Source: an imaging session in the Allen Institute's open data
# Visual cortex remembers a new picture for minutes, and sees it best when the mouse runs

When a picture returns to the screen, the excitatory cells of this mouse's visual cortex respond according to how long it has been away. While the mouse ran, a picture absent for under half a minute drew little more activity than a routine repeat. One absent for over two minutes drew twice as much. The task needs a memory of half a second, but the circuit kept a separate trace of each picture that lasted hundreds of times longer.

The mouse also supplied an experiment of its own. Four times it left its job of licking for water and ran for about five minutes. In those spells its cortex responded twice as strongly as at rest and told the pictures apart with a quarter as many cells, yet it answered only 2 of 102 picture changes. Its legs show that it noticed many of the others.

## The circuit and the experiment

Primary visual cortex (V1) receives signals from the eye through the thalamus, mainly in layer 4. Activity passes from there to layers 2 and 3 above and to layer 5 below, which sends output to the midbrain and other distant targets. The neighbouring lateromedial area (LM) is a main partner of V1, and the two are connected in both directions.

A six-month-old male mouse, head-fixed but free to run, watched natural pictures flash for 250 ms every 750 ms. One picture repeated, typically for 11 seconds, and then another replaced it. Licking at the change earned water, and licking too early postponed the change. About 4% of flashes were left out. The mouse had learned the task with other pictures, and this hour was its first encounter with these eight.

Two-photon imaging of the calcium indicator GCaMP6f followed 1,015 excitatory cells about 11 times a second. Of these, 756 lay in V1, at nominal depths of 75, 175, 275 and 340 µm, and 259 lay in LM, at the upper three depths. Unless stated otherwise, a response is activity inferred from calcium in the half second after a flash begins.

The basic picture was the usual sparse one. Some 58% of cells distinguished among the pictures, and 71% of those had a single picture that drove them at least twice as well as any other. A change evoked 1.6 times the population activity of the repeats before it. An omitted flash let activity fall to a quarter and clearly excited only about ten cells. All measurements below come from this one session.

## 1. Each picture leaves a trace that lasts for minutes

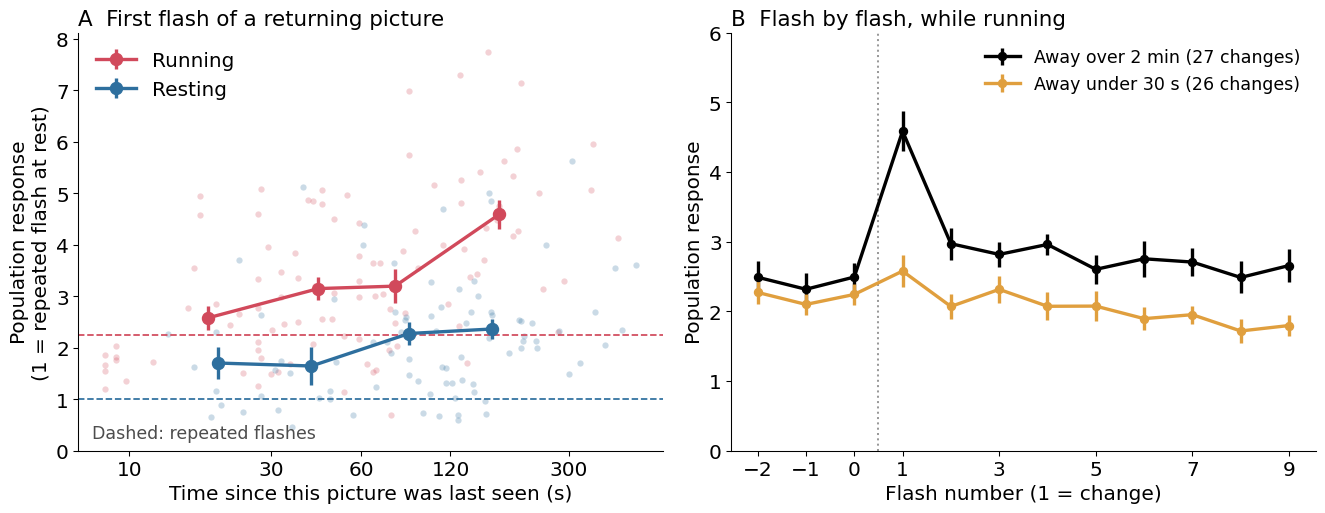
Pictures returned 210 times, after absences of 8 seconds to 8 minutes. The longer the absence, the larger the response (panel A; bars are standard errors). The memory is thus a form of adaptation, in which seeing a picture weakens later responses to it. During running, the first flash evoked 1.2 times the response to a repeat after absences under 30 seconds, and 2.0 times after absences over two minutes. The nine fastest returns, within 15 seconds, evoked no more than a repeat, although the picture had just changed. At rest the same trend ran from 1.7 to 2.4 times.

Recovery was slow. With picture, running, pupil size and time in the session held equal, responses exceeded those to the quick returns by 24% after one to two minutes, 46% after two to four minutes and 63% after longer (95% interval, 26 to 105%). Differences remained even among absences longer than a minute, by which time about six other picture changes had usually intervened. The trace also outlasted the first flash: a recently seen picture was still answered more weakly on its ninth (panel B).

The memory belonged to the particular picture. The response correlated at 0.41 with that picture's absence, whereas the absences of other pictures gave only chance values, within about ±0.14. The effect appeared in both areas, in both halves of the hour and at every depth, though only faintly at 340 µm. It was present in the first 125 ms, before the mouse could react, and long absences did not reliably dilate the pupil more.

Simple fatigue of the responding cells explains little of it. In 331 cells driven well by two pictures, the response to one depended nearly four times more on that picture's own absence than on the other's. A tired cell should have been weakened by both alike. The likelier seat of the memory is the set of inputs that each picture uses, either depressed excitatory synapses or picture-specific inhibition. It could also be partly inherited from the thalamus.

Other work has modelled this task with synapses that recover with a time constant of 1.5 seconds (Hu and colleagues, 2021, PMC8480767). Such synapses cannot hold what these cells held. Slower processes are known, since mouse V1 habituates over seconds, minutes and days through partly distinct mechanisms (Chaloner and Cooke, 2022, PMC9033275). Here, much of what looks like a change signal reports how recently the picture was seen. Licking did not follow that grading: at rest the mouse was no more likely to lick after long absences.

## 2. Cells at one depth lead in both areas

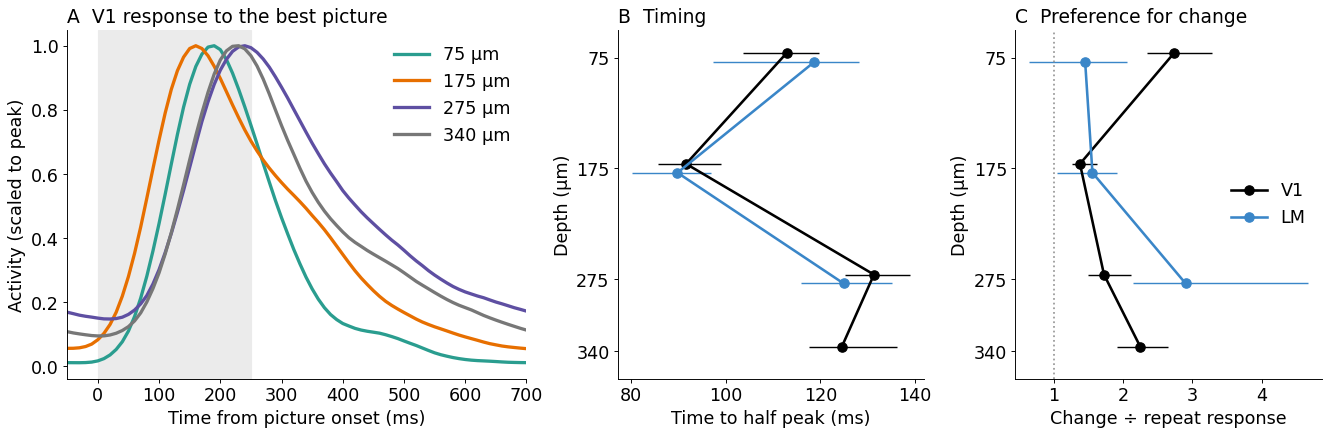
Cells at 175 µm answered first (panels A and B; bars are 95% intervals). Among cells that responded while the picture was on, calcium reached half its peak in about 90 ms at this depth, in both V1 and LM. V1 cells at 75 µm followed about 20 ms later, and the deep cells of both areas 30 to 40 ms later. Depth mattered more than area. V1 had no detectable lead over LM, although scanning the areas in turn could hide one of 10 to 20 ms. The 175 and 275 µm planes were scanned at the same instant, so scanning order cannot explain their difference. Deep cells did have slightly slower calcium transients, which may account for some of their lag.

The leading depth also seemed to mark the picture's disappearance. There, 18% of selective cells responded to their best picture only after it had gone, typically about 75 ms after. At the other depths 8% did so. The excess lay in V1, with no such difference between depths in LM. These late cells hardly cared whether the picture was a change or a repeat.

Fast responses to both onset and offset are what one expects close to the thalamic input. The 175 µm plane in V1 was also packed with small cell bodies, while those in the deepest plane were about half as large again in cross-section. My guess is that the nominal depths understate the true ones, so that the leading cells lie in or near layer 4 and the deepest in layer 5. No anatomy confirms this, and 175 µm would ordinarily be assigned to layers 2 and 3.

## 3. The preference for change grows beyond the leading cells

The earliest cells were among the least impressed by change (panel C above). At 175 µm, the median selective cell answered a change 1.4 times as strongly as a repeat in V1 and 1.6 times in LM. In V1 the ratio rose to 2.7 at 75 µm, 1.7 at 275 µm and 2.3 at 340 µm. Deep LM cells reached 2.9. Thirty deep LM cells signalled whether a flash was a change with 71% accuracy, against about 60% for thirty cells at the leading depth, where chance is 50%.

The pattern has exceptions. The 11 selective cells in superficial LM favoured change no more than the leading cells did. In V1 at 275 µm, summed activity favoured change no more than at 175 µm, although the typical cell did. The contrast between depths was also milder in the calcium signal itself, at 1.4 to 1.5 for the leading depth and 1.7 to 2.1 elsewhere.

A plausible mechanism is that each further synapse adds its own depression, and each further firing threshold turns a modest loss of input into a larger loss of output. The leading cells would then report what is on the screen fairly faithfully, while their targets emphasise what has not been there lately. The minutes-long trace was already fully present at the leading depth, so it probably arises there or earlier.

## 4. Running doubled the response while licking collapsed

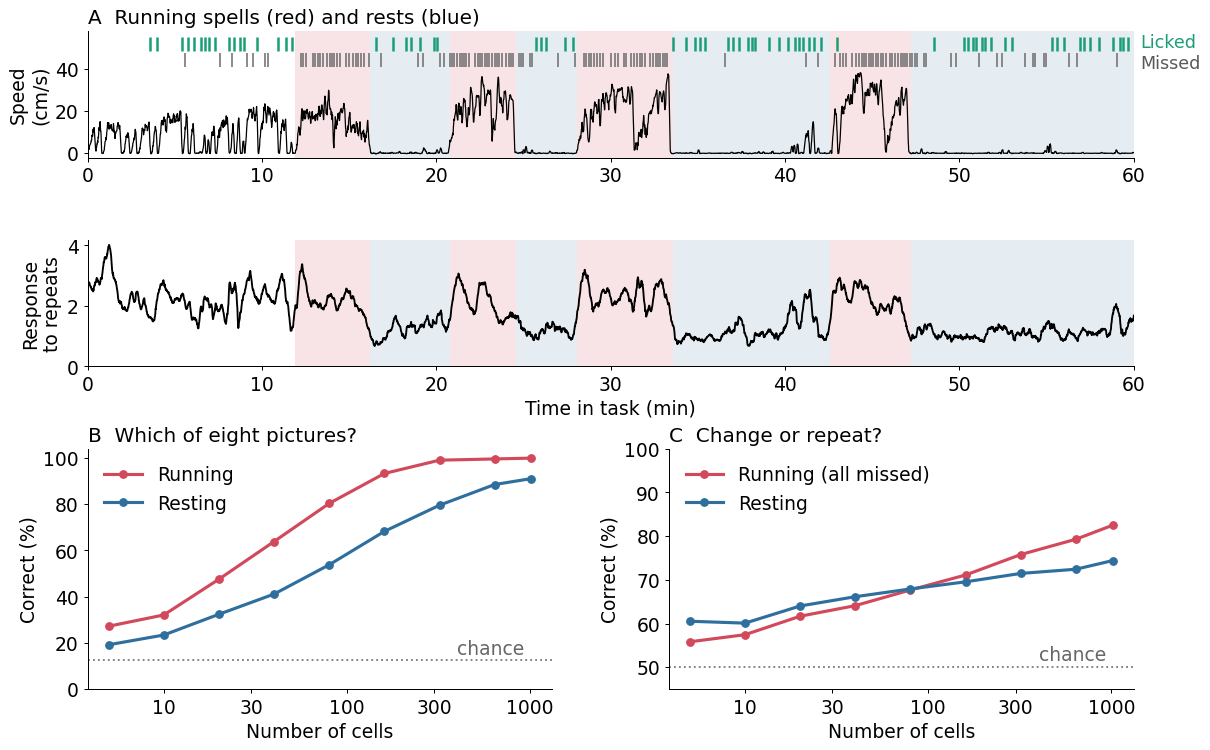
For the first 12 minutes the mouse mixed running with licking and caught 17 of 24 changes. Running itself was therefore no bar to the task. After that it alternated between two ways of life (panel A). In four rests it licked at 52 of 86 changes, and impulsively at 19% of repeats. In four running spells, averaging 20 cm/s, it licked at 2% of changes and about as few repeats. With so few early licks to postpone them, changes then came about twice as often.

The cortex moved in the opposite direction at every switch. Repeated pictures evoked 2.2 times as much activity during running (95% interval, 2.1 to 2.4), and 84% of selective cells responded more. The boost acted like a switch, being nearly complete at 2 to 5 cm/s. At a matched, intermediate pupil size running still gave about 1.8 times the response, although the gap nearly closed in the rare resting moments when the pupil was widest. The boost also held at matched brain motion, and remained 1.8-fold after stricter removal of the glow from surrounding tissue. In front of a grey screen, running raised summed activity in deep V1 but excited no more cells than it suppressed, so for most cells it amplified visual drive.

The code became much more economical (panel B). About 80 randomly chosen cells identified the picture from one new flash with 80% accuracy during running. At rest this took about 330 cells. The whole population was virtually perfect during running and 91% correct at rest. It was largely the same code, because a readout fitted at rest worked almost perfectly during running. The benefit went with running and did not require giving up the task. When the mouse ran in the first 12 minutes, while still licking, its cells responded at least as strongly and identified the picture just as well.

Change was harder to read than identity and gained less from running (panel C). All cells together separated a change from the preceding repeat 82% of the time for changes missed while running, and 74% of the time at rest. Small groups did no better during running.

Better visual coding during locomotion is well established (Christensen and Pillow, 2022, PMC8967903). It is often attributed to VIP interneurons, which release excitatory cells by inhibiting other interneurons, although that account is incomplete (Dipoppa and colleagues, 2018, PMC5946730). This session shows how far coding and performance can part. It also poses a problem for any circuit downstream. A routine repeat during running evoked almost as much total activity as a rewarded change at rest, so no fixed threshold on that activity could detect changes in both states.

## 5. Missed changes still reached the legs

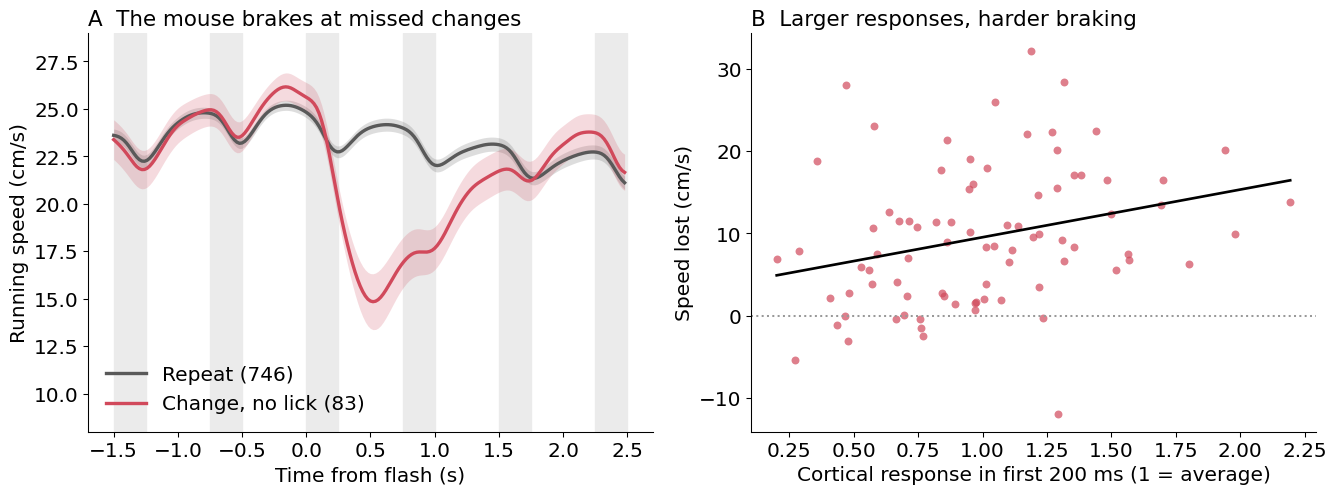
The running mouse braked at changes that it did not report. Across 83 changes met at speed and with no lick nearby, it slowed from 26 to 16 cm/s on average, compared with a loss of 1.4 cm/s after repeats (panel A). Braking began 150 to 200 ms after the picture appeared, well ahead of the 400 ms that a typical lick took. It occurred in all four spells. The mouse lost more than 5 cm/s after 59% of these changes and after 23% of repeats.

The cortical response tracked how hard it braked. For a given picture, speed and time in the session, a larger population response in the first 200 ms went with a larger loss of speed (panel B; correlation 0.33, p = 0.004). Responses to repeats had no such relation. Whether the cortex led is less clear. In the first 125 ms, before braking began, the correlation was 0.24, and it fell to an unreliable 0.16 once the picture's absence was also held equal.

The link to licking was weaker. At rest, changes that drew a lick evoked about 1.3 times as much activity in the first 200 ms as those that did not, but the difference was unreliable (p = 0.1) and all but absent in the first 125 ms. The population pattern marked them as changes no more reliably. Changes missed during running evoked more activity than changes caught at rest.

Many misses were thus failures to lick at something the mouse had detected. One guess is that deep cortical cells drive braking through the superior colliculus, a midbrain structure that can halt locomotion, while licking needs a further motivational gate. Braking could equally be the first step of a learned stop-and-lick sequence that the mouse then abandons. The correlation does not show that cortex causes it.

## 6. Cells driven by the same flash fluctuate together across areas

Single cells were unreliable and only weakly correlated. The median selective cell gave a detectable response to 14% of repeats of its best picture during running and 5% at rest. Flash-to-flash fluctuations of two cells correlated at less than 0.01 on average, or 0.02 to 0.04 in the calcium signal itself, and the strongest shared pattern held only 2% of the variance. Even these weak correlations mattered at rest. Without them, the whole population would have identified the picture virtually every time.

In groups of cells the shared fluctuations added up. Each picture was preferred by 25 to 100 cells in V1 and 9 to 32 in LM. When the V1 group answered a flash unusually well, so did its LM counterpart, with a correlation of 0.48 at rest and 0.32 during running. With speed, pupil, gaze, brain motion and the activity of all other cells held equal, the correlations were still 0.27 and 0.18, but only about 0.03 while other pictures were being shown. The coupling did not require a shared favourite. Cells that the picture drove, but that preferred another, followed the group in the other area just as closely.

Running steadied these groups. The V1 group's response varied from flash to flash by 109% of its mean at rest, and by 44% during running. A likely reading is that a fluctuating gain or common input scales whichever cells a flash drives in the two areas, and that at rest they sit near threshold and succeed or fail together. No special wiring between like-tuned cells is needed to explain this.

## 7. The most superficial cells faded early in the hour

Some responses were largest while the pictures were newest. For seven of the eight, the first flash the mouse ever saw evoked 1.5 to 2.4 times the response to later appearances during running. At matched running, responses to repeats at 75 µm in the last 20 minutes were 62% of their size in the first 12 minutes in V1, and 66% in LM. The other five planes ended between 77 and 116%. The superficial fall came in the first 20 minutes or so and then levelled off.

Other work shows that new pictures drive VIP interneurons in the upper layers whereas pictures made familiar by training do not (Garrett and colleagues, 2020, PMC7043888). A waning of that drive could return superficial excitatory cells to stronger inhibition. This is the least secure finding, however. The fall coincided with the mouse's first long lapse from the task, resting brightness in the two superficial planes fell by 9% and 3%, and the tissue shifted slowly, so waning engagement or drifting focus may explain it. In the calcium signal itself, V1 at 175 µm faded just as much.

## What the session suggests

The size of a response in these cells reflected at least two things besides the picture: the time since that picture was last seen, and whether the mouse was running. Each could alter it about twofold, and the preference for change varied about as much with depth. Which cells responded still identified the picture, and the decision to lick seems to have been gated elsewhere. Whether the minutes-long trace is special to the first day with new pictures, perhaps as an early step towards lasting familiarity, is a question that one hour in one mouse cannot settle.

